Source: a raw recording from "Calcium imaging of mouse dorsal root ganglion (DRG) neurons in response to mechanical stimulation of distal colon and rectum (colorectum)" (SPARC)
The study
The authors keep dorsal root ganglia (DRGs, T12 to S1) connected to the colorectum ex vivo in warm Krebs solution. They apply distension, mucosal shear and then chemicals to the gut to ask which DRG neurons respond and at which spinal levels. VGLUT2-Cre mice crossed with Ai95D express GCaMP6f (brighter when calcium rises) in VGLUT2 sensory neurons.

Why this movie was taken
It is one of many recordings made to survey responses across ganglia, stimuli and animals, and was not chosen for what it shows. It films an L2 DRG of mouse 20200611 (male, 20 weeks, zymosan group) in widefield. The stimulus, read from the file name, is fluid flow along the colorectal lining (mucosal shear); its onset is not recorded. Top: GCaMP6f fluorescence, reduced in size. Bottom: the same field aligned, showing each spot's rise over baseline relative to its surroundings (black none, white 4%), lightly smoothed. It hides field-wide changes, and movement, focus shifts or debris can light it up. 175 frames, given as 0 to 34.8 s, one in 12 kept, so brief events can be missed; the record's frame rate and pixel size do not fit this file. Scale unknown. Only a small share of the neurons serve the colon.

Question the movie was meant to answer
Does calcium change in any neurons of this ganglion during the recording, and if so where and when?

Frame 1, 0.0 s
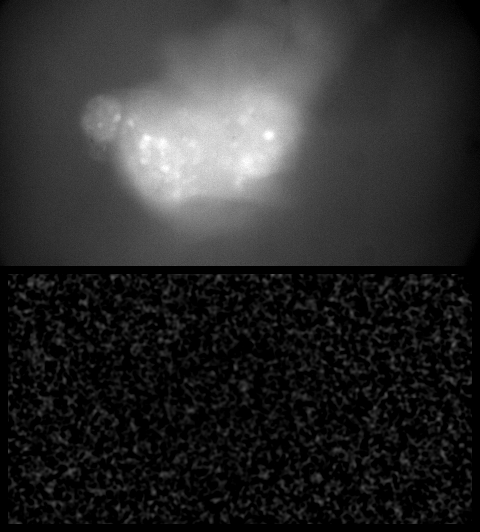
This L2 dorsal root ganglion houses the cell bodies of sensory neurons, each with an axon that splits toward a peripheral target and the spinal cord. The few that serve the colorectum probably reach it through the lumbar splanchnic nerves; tracing from the mouse distal colon labels mainly L6, with far fewer cells in S1 and T13 to L1 (PMC11263295). When flow shears the lining, mechanosensitive endings there should fire, directly or after epithelial cells release transmitters. Spikes that reach the soma open voltage-gated calcium channels, and GCaMP6f reports the calcium entry in VGLUT2 neurons, which include most colorectal afferents (PMC6513768). The experiment asks which somata respond. The mouse belongs to the zymosan group; in other studies intracolonic zymosan sensitizes colorectal afferents, but one animal cannot test that here.

One neuron already stands slightly above its baseline: a faint spot lies over a dim soma in the cluster farthest from the side lobe, hard to tell by eye from the speckle, which is as strong outside the ganglion as over it. Compact bright somata cluster toward both sides of the ganglion, and a small rounded lobe beside it holds several more, perhaps an outlying group of neurons. Their brightness could mean strong reporter expression, high resting calcium or injury, so it does not show firing. The diffuse glow between them is probably out-of-focus neurons deeper in the tissue, which could dilute small responses.

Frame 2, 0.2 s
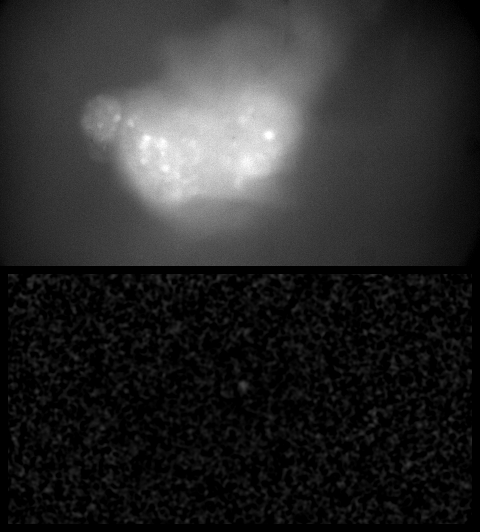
One neuron is already slightly active, or already holds more calcium than its baseline, rather than just starting to respond. A soma-sized spot stands clearly above the speckle over the dim soma in the cluster farthest from the side lobe, on the side of the brightest cell that faces the ganglion's centre. It was there at 0.0 s too and now reads just under 1% above baseline, so no onset has been seen. In earlier recordings from lumbosacral DRG, a single action potential usually raised GCaMP6f by more than 3% and the signal returned to baseline in 1 to 2 s (PMC6513768). This cell therefore looks unlike one that has just fired, though out-of-focus glow may dilute it; a tail of older calcium or a baseline offset would also fit.

The other somata, including the brightest ones and those in the lobe, show no distinct rise. Nothing yet links this cell to the colorectum or to shear.

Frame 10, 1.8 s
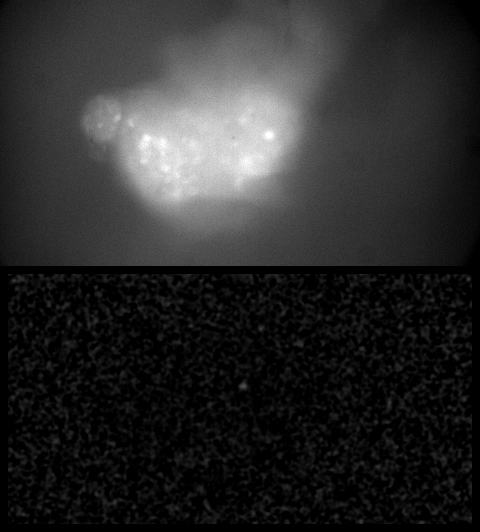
One neuron, the dim soma beside the brightest cell, is holding a small, steady signal above its baseline rather than building a calcium transient. Its spot stays over the same soma at every kept frame from 0.2 to 1.8 s, at about 0.7 to 1% above baseline, which random noise would not do, and it shows no clear growth.

A burst of spikes starting now should have produced a rise by this point, so fresh strong firing is unlikely. The cell may instead be firing at a low rate or clearing calcium slowly after activity before the recording; pumps and mitochondrial release can prolong such tails in sensory somata. Local bleaching or an offset in the baseline could also mimic it. The ganglion itself holds still, so movement is a poor explanation.

No other soma, including those in the side lobe, rises distinctly from the speckle. With the shear onset unknown, this quiet could be either pre-stimulus rest or a lack of response.

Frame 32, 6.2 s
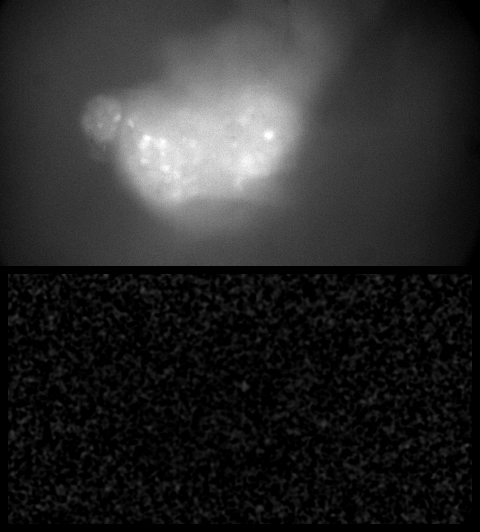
The neuron beside the brightest cell is slowly losing its small signal and has not gone on to a full calcium transient. Its spot stays over the same soma through to 6.2 s, falling from just under 1% above baseline at about 2 s to about 0.6%, with one brief dip at 5.8 s that nearly reaches the noise. The ganglion stays still and its somata equally sharp throughout, so a focus shift does not readily explain the loss. A slow decline fits calcium being pumped out after earlier activity better than steady low-rate firing. A GCaMP6f transient in these somata usually ends within 1 to 2 s (PMC6513768), so a tail this long would have to come from the cell's calcium, from bleaching of this one cell or from a drifting baseline.

No other neuron, in the main ganglion or the lobe, rises lastingly above the speckle. No strong recruitment by shear is visible so far, though brief firing between kept frames or a later stimulus onset remains possible.

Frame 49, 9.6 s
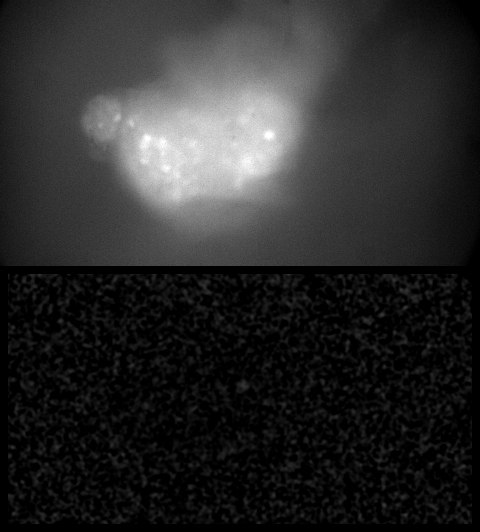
The ganglion is now being moved, probably by events in the attached gut, while its neurons stay quiet. After lying still for about seven seconds, it jerks at 7.4 s and then wobbles by a few hundredths of the brightest soma's width. Two other shear recordings in this dataset, one of them from an S1 ganglion of another mouse, begin to shift at about 6 to 7 s, and a distension recording from another animal shifts in steps. Nerves and connective tissue can transmit gut movement, so flow through the colorectum probably starts here, although a muscle contraction or a disturbance of the bath could also tug on the ganglion.

The neuron beside the brightest cell keeps its small signal, at about 0.6 to 0.7% above baseline with brief dips near 7.8 and 8.7 s. It was already there before the movement and does not step up with it, so shear is not its likely source.

No other soma, in either cluster or the lobe, shows a lasting rise.

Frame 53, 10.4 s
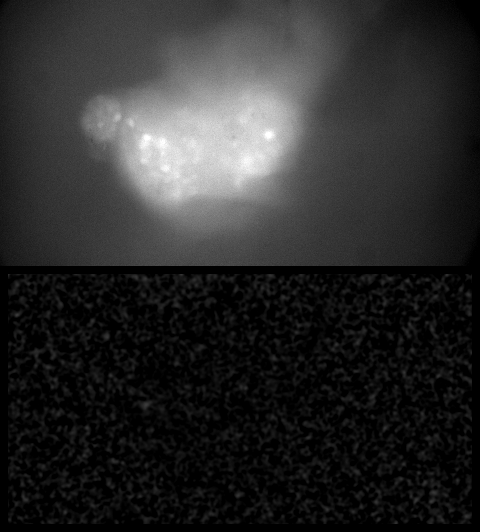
A second neuron shows a small signal while the ganglion is drifting, and the dim soma beside the brightest cell weakens without vanishing. The new candidate is a bright soma in the cluster nearest the side lobe: a spot appears over it at 10.2 s and is slightly clearer at 10.4 s, at about 0.7% and so well below the rise of more than 3% usually seen for one spike in DRG somata (PMC6513768).

Calcium is not the only explanation. The ganglion has shifted further since 9.6 s, and a bright soma with steep edges is the kind of cell that residual movement or focus change can light up. A real transient should be confined to this soma and decay smoothly, whereas a movement signal should come back as the tissue wobbles.

The dim soma reads about 0.4% at 10.4 s, down from about 0.6% at 10.0 s and just above the noise, continuing its slow loss. No other neuron, including those in the lobe, rises distinctly, so shear recruitment remains unproven.

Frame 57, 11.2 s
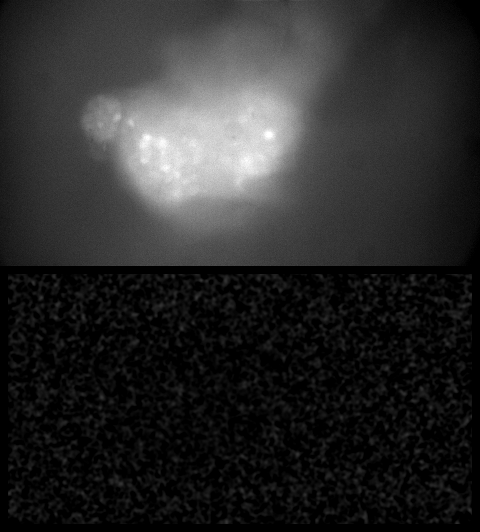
The second neuron, the bright soma near the side lobe, does not build a calcium transient: its weak spot flickers between about 0.4 and 0.7% until 11.0 s, never growing, and sinks back into the speckle at 11.2 s. In sensory somata calcium usually enters faster than it clears, so a spike or burst should have given a sharp peak and a smooth tail rather than this uneven plateau. Corrected for the ganglion's movement, its fluorescence shows no clear step. Residual movement or a small focus change fits better, although a very small calcium rise cannot be excluded, especially as the time scale is uncertain.

The dim soma beside the brightest cell stays faintly above baseline, at about 0.4%, and is still detectable at 11.2 s, so its signal is ebbing rather than switching off.

No other neuron, including those in the lobe, rises above the speckle. If the movement marks the start of flow, the first few seconds of shear have not visibly recruited these neurons.

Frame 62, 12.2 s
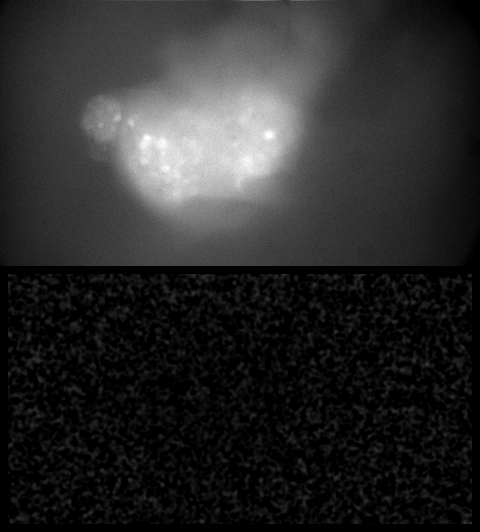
No neuron in the ganglion fires a detectable calcium transient over this second, although the ganglion keeps drifting and wobbling as if flow in the gut were still pulling on it. Both clusters and the side lobe stay near noise level on the change map.

The dim soma beside the brightest cell continues its gradual loss: its signal falls from about 0.4% above baseline at 11.2 s to about 0.3%, the edge of the noise, by 12.2 s. A fade this smooth suits calcium being cleared, bleaching or a drifting baseline better than firing that stops abruptly. The bright soma near the lobe shows no delayed rise, which supports reading its earlier flicker as movement or focus.

This quiet is expected if few or none of the visible neurons serve the colorectum. In mouse splanchnic nerves, mucosal afferents are only about 4% of the mechanosensitive fibres and the muscular-mucosal class is absent (PMC6288476), so few neurons at this level should respond to shear.

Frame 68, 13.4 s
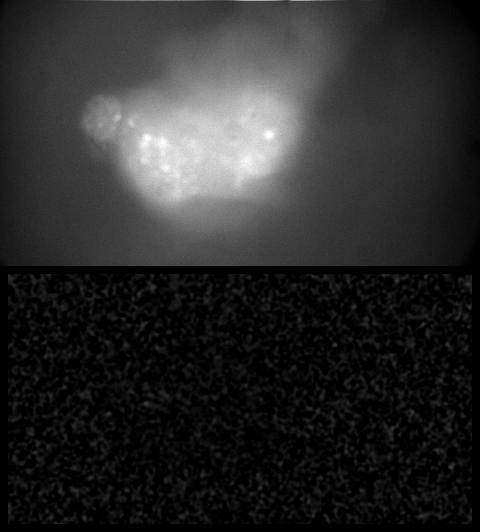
No neuron shows a calcium response that outlasts the flicker from 12.2 to 13.4 s, while the ganglion goes on drifting and wobbling. The map's random fluctuations are just as strong over the empty surroundings, so they do not report calcium.

The bright soma near the lobe lights up weakly again at 13.4 s, at about 0.6%, with a fainter streak over its neighbours. A signal that returns at similar size over several adjacent bright somata, in tissue that is being rocked, points to movement or a small depth shift rather than to one neuron firing.

The dim soma beside the brightest cell hovers at the edge of detection: it drops into the noise at 12.4 s, reappears faintly at about 13.0 s and is below the noise limit again at 13.4 s. That fits a slow approach to baseline.

Strong, sustained firing by a visible neuron should have shown by now. Shear-sensitive afferents may lie elsewhere, out of focus or in other ganglia.

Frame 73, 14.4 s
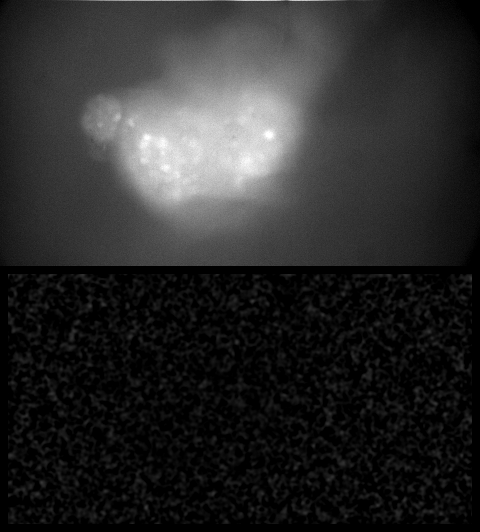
The ganglion's neurons show no spike-like calcium transient over this second. The weak spot over the bright soma near the lobe holds at 13.6 s, dims at 13.8 to 14.0 s and is gone by 14.4 s, at no more than about 0.6% above baseline. Its fade could be a tiny calcium tail, but neighbouring somata flickered with it and the ganglion is still moving, so movement remains likelier. The dim soma beside the brightest cell climbs faintly out of the noise, to about 0.5% at 14.0 s, and sinks again by 14.4 s, so its early signal has not ended completely.

The speckle is, if anything, weaker over the bright ganglion than over the surroundings, probably because more light there means less relative noise. A rise of 2% of local brightness in an in-focus soma would stand out clearly, so firing of the usual size should not be missed there, whereas activity in deeper or diluted cells could be. Shear is probably flowing, but nothing in the movie records it directly.

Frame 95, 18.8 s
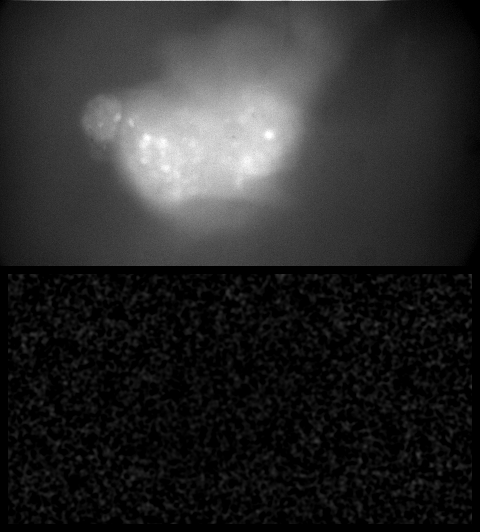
The ganglion's neurons stay without a clear calcium transient through these four seconds, even as the ganglion's wobble strengthens. Mucosal afferents are generally silent at rest and fire a brief burst when the lining is stroked (PMC6288476), so this is what resting neurons, or neurons whose targets are not being stimulated, should look like. It also gives no sign of strong ongoing firing in the visible cells, which inflammation can provoke in other preparations, though one quiet ganglion says nothing about zymosan itself.

The bright soma near the lobe flickers again at about 15.4 and 17.4 s, each time below 0.7% and for only a few kept frames. Its repeated return during the wobble strengthens the case for movement or focus over firing, though repeated small calcium rises cannot be fully excluded.

The dim soma beside the brightest cell sinks further, reappearing faintly at about 15 and 18 s and lost by 18.8 s. This ragged fade suits one slow return to baseline better than new bouts of firing.

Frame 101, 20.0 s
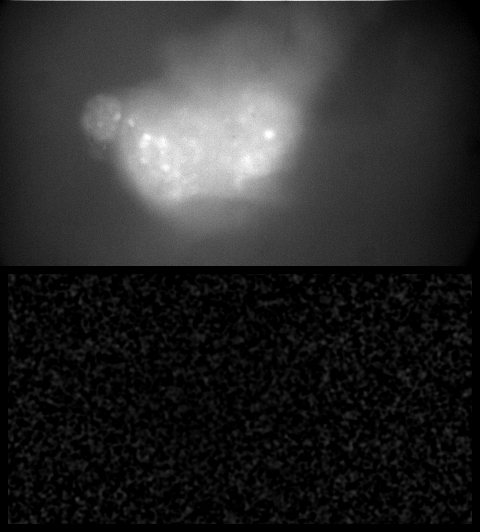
The ganglion's neurons show no lasting calcium response from 18.8 to 20.0 s, while the ganglion itself keeps wobbling rhythmically. The bright soma near the lobe flickers once more at 19.4 to 19.6 s, at about 0.6%, and is back in the speckle by 20.0 s. Like its earlier flickers it is short and small, and it comes while the tissue is being rocked, so movement or a small depth shift still explains it better than calcium entry.

The dim soma beside the brightest cell no longer rises above its map baseline. The map shows nothing below that level, so a further loss of calcium would not appear there.

The map compares each spot with its surroundings, so a slow rise shared by many neurons would be hidden, but the fluorescence shows no general brightening either. The simplest reading is that little spiking reaches these somata, most likely because the visible neurons do not respond to the flow that is probably running.

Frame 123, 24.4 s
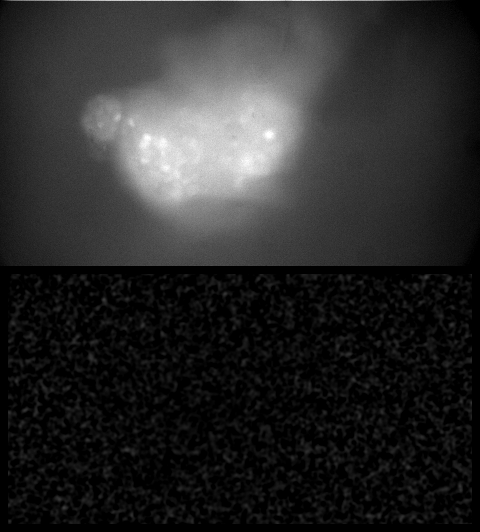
The ganglion's neurons show no spike-like calcium response from 20.0 to 24.4 s, though the ganglion is now rocked by close to a tenth of the brightest soma's width. The bright soma near the lobe flickers weakly at about 21.0 to 21.4 s, again well below 1%, as it has repeatedly during the wobble. The dim soma beside the brightest cell stays at or below its map baseline, and its fluorescence relative to its surroundings goes on drifting down.

At 20.8 s the speckle briefly thins over the lower part of the ganglion and is back by 21.4 s. The map cannot show falls in fluorescence, so this could be a momentary dip across many cells, but the somata near the lobe also lose sharpness at 20.6 s, and a jolt or focus change is likelier than their calcium falling and recovering together.

If shear has been running since the ganglion began to move, this longer silence starts to look like a lack of strong response in the in-focus neurons rather than mere rest.

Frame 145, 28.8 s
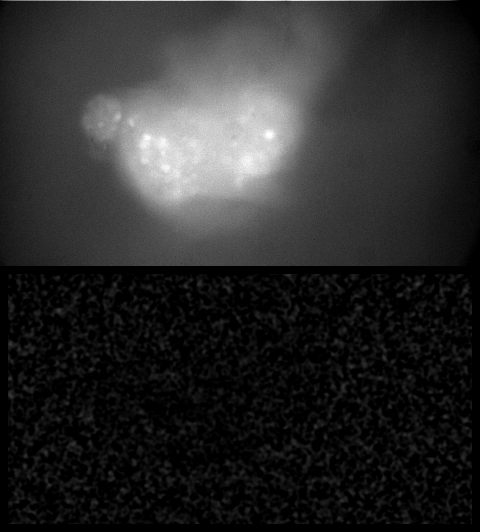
The ganglion's neurons fire no detectable calcium transient from 24.4 to 28.8 s, while the ganglion is rocked as strongly as at any time so far. The bright soma near the lobe flickers weakly at about 26.4 and 27.8 s, still well below 1%, and the dim soma beside the brightest cell gives no rise.

At 28.0 s a faint streak runs along the ganglion's margin below the brightest cell, and it is gone by 28.8 s. Calcium entering a firing neuron should fill a rounded soma and fade smoothly, so a streak along the tissue edge marks movement of the ganglion, which the wobble of all its somata together confirms.

Rhythmic rocking of this kind would suit pulses of flow, or gut contractions, pulling on the ganglion through its nerves; the sampling is too uncertain to give its true rate. If shear is the cause, the visible neurons have now been through some twenty labelled seconds of it without a clear response.

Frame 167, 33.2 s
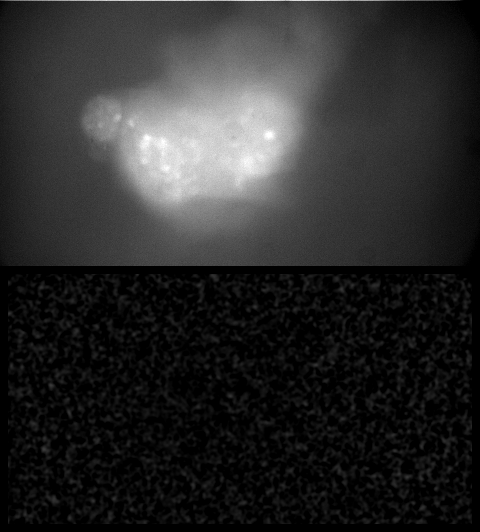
The ganglion springs back and falls still, probably because flow in the gut has stopped, and no neuron answers with a calcium transient. Between 29.0 and 29.8 s it returns most of the way to its starting position, and the rhythmic wobble ends with it. Two other shear recordings in this dataset recoil at about 28 to 29 s as well, which fits one timed stimulus better than a chance muscle relaxation, though the flow itself is not recorded here.

With the tissue still, the bright soma near the lobe stops flickering, further evidence that its weak spots came from movement. The dim soma beside the brightest cell does not recover its early brightness when the ganglion regains its place, so its slow loss was not simply displacement. At 31.8 s a faint patch appears beyond the ganglion's margin with no distinct soma beneath it, and is best read as noise.

The in-focus neurons thus gave no convincing response while the ganglion was moving, nor when it stopped; weak or deeper responses remain possible.

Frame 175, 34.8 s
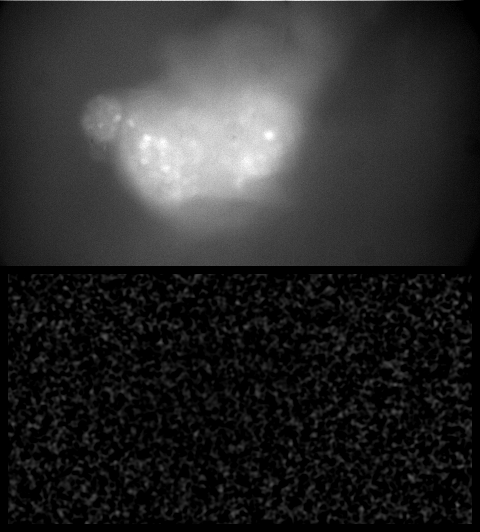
The ganglion's neurons end the recording at rest and without a convincing calcium transient: no soma in either cluster or in the side lobe rises above the speckle from 33.2 to 34.8 s. The speckle itself strengthens abruptly at 34.8 s, but it does so across the whole field, including the empty surroundings. Neurons firing together would light up soma by soma, so this is noise, probably because the last frame has fewer neighbours to be smoothed with.

The one neuron that clearly changed is the dim soma beside the brightest cell, and it changed downward. Its brightness relative to its surroundings fell by nearly 2% over the recording, before, during and after the ganglion's movement, while the other somata checked stayed nearly level. Slow calcium clearance would fit, but bleaching or drift of this one cell remains possible, and shear is an unlikely cause.

Shear probably ran from about 7 to 29 s, and it drove no strong response in the in-focus VGLUT2 neurons. That suits a ganglion where few visible cells serve the colorectum, though weak, brief or deep responses cannot be excluded.

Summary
This L2 ganglion houses the somata of VGLUT2 sensory neurons; a small share probably serve the colorectum. When shear excites their endings, spikes that reach the soma should admit calcium and brighten GCaMP6f. Over 34.8 s, no soma showed a convincing transient. The one clear change was a loss: a dim soma beside the brightest cell stood almost 1% above its map baseline at first, ebbed gradually, and was in the noise after about 18 to 19 s. Its fluorescence relative to its surroundings went on falling, by nearly 2% in all. It never showed an onset, so calcium slowly returning to rest, bleaching or drift of this one cell could explain it. The whole ganglion jerked at 7.4 s, drifted and wobbled rhythmically, then sprang back at 29.0 to 29.8 s. That probably marks the shear flow pulling on the attached tissue. A bright soma near the side lobe flickered weakly and repeatedly, mainly during this movement, and stopped with it, so movement or focus is the likelier cause. Stronger speckle at 34.8 s spanned the whole field, so it was not firing.

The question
The movie answers mostly no. In the in-focus somata no spike-like calcium rise was found; added test rises of 2% of local brightness were almost always detected, but rises of 1% usually were not. For comparison, a single spike in DRG somata usually gives more than 3% (PMC6513768), and a shear recording of an S1 ganglion in this dataset shows two somata rising clearly. One neuron, the dim soma beside the brightest cell, changed downward from the start. Its fall began before the ganglion moved and did not reverse when it sprang back, so shear is an unlikely cause. The flow is not recorded, but if the movement marks it, shear ran from about 7 to 29 s and the visible neurons did not respond strongly. That would fit the scarcity of shear-sensitive afferents in the splanchnic nerves (PMC6288476). Brief or weak responses, deep neurons and changes shared across the field could still be missed.

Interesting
1. The dim soma lost about a quarter of its contrast over its surroundings, while 77 other bright spots checked changed little. A neuron recovering from calcium loaded before the recording would fit, perhaps after an earlier stimulus. Confidence is high that the fall is real and confined to this cell, low that it is calcium. Full-rate traces, a calcium-insensitive reference dye, and recordings that start well after the last stimulus would test it.

2. The ganglion's movement may report the stimulus. Two other shear recordings, from this ganglion and from an S1 ganglion, move and recoil at similar times, and a distension recording of another animal shifts in steps; a T13 shear recording does not show the pattern. Confidence is moderate. Logging the valve signal, or running flow with the nerves clamped, would show whether movement can date the onset, and whether it alone lights up bright somata.

3. The side lobe holds several fluorescent somata apart from the main ganglion. It may be an outlying neuron group, though it could be tissue displaced in dissection. Confidence is moderate that these are neurons, low on their origin. Clearing the tissue, staining neurons and tracing from the colon would show whether it is connected and serves the gut.

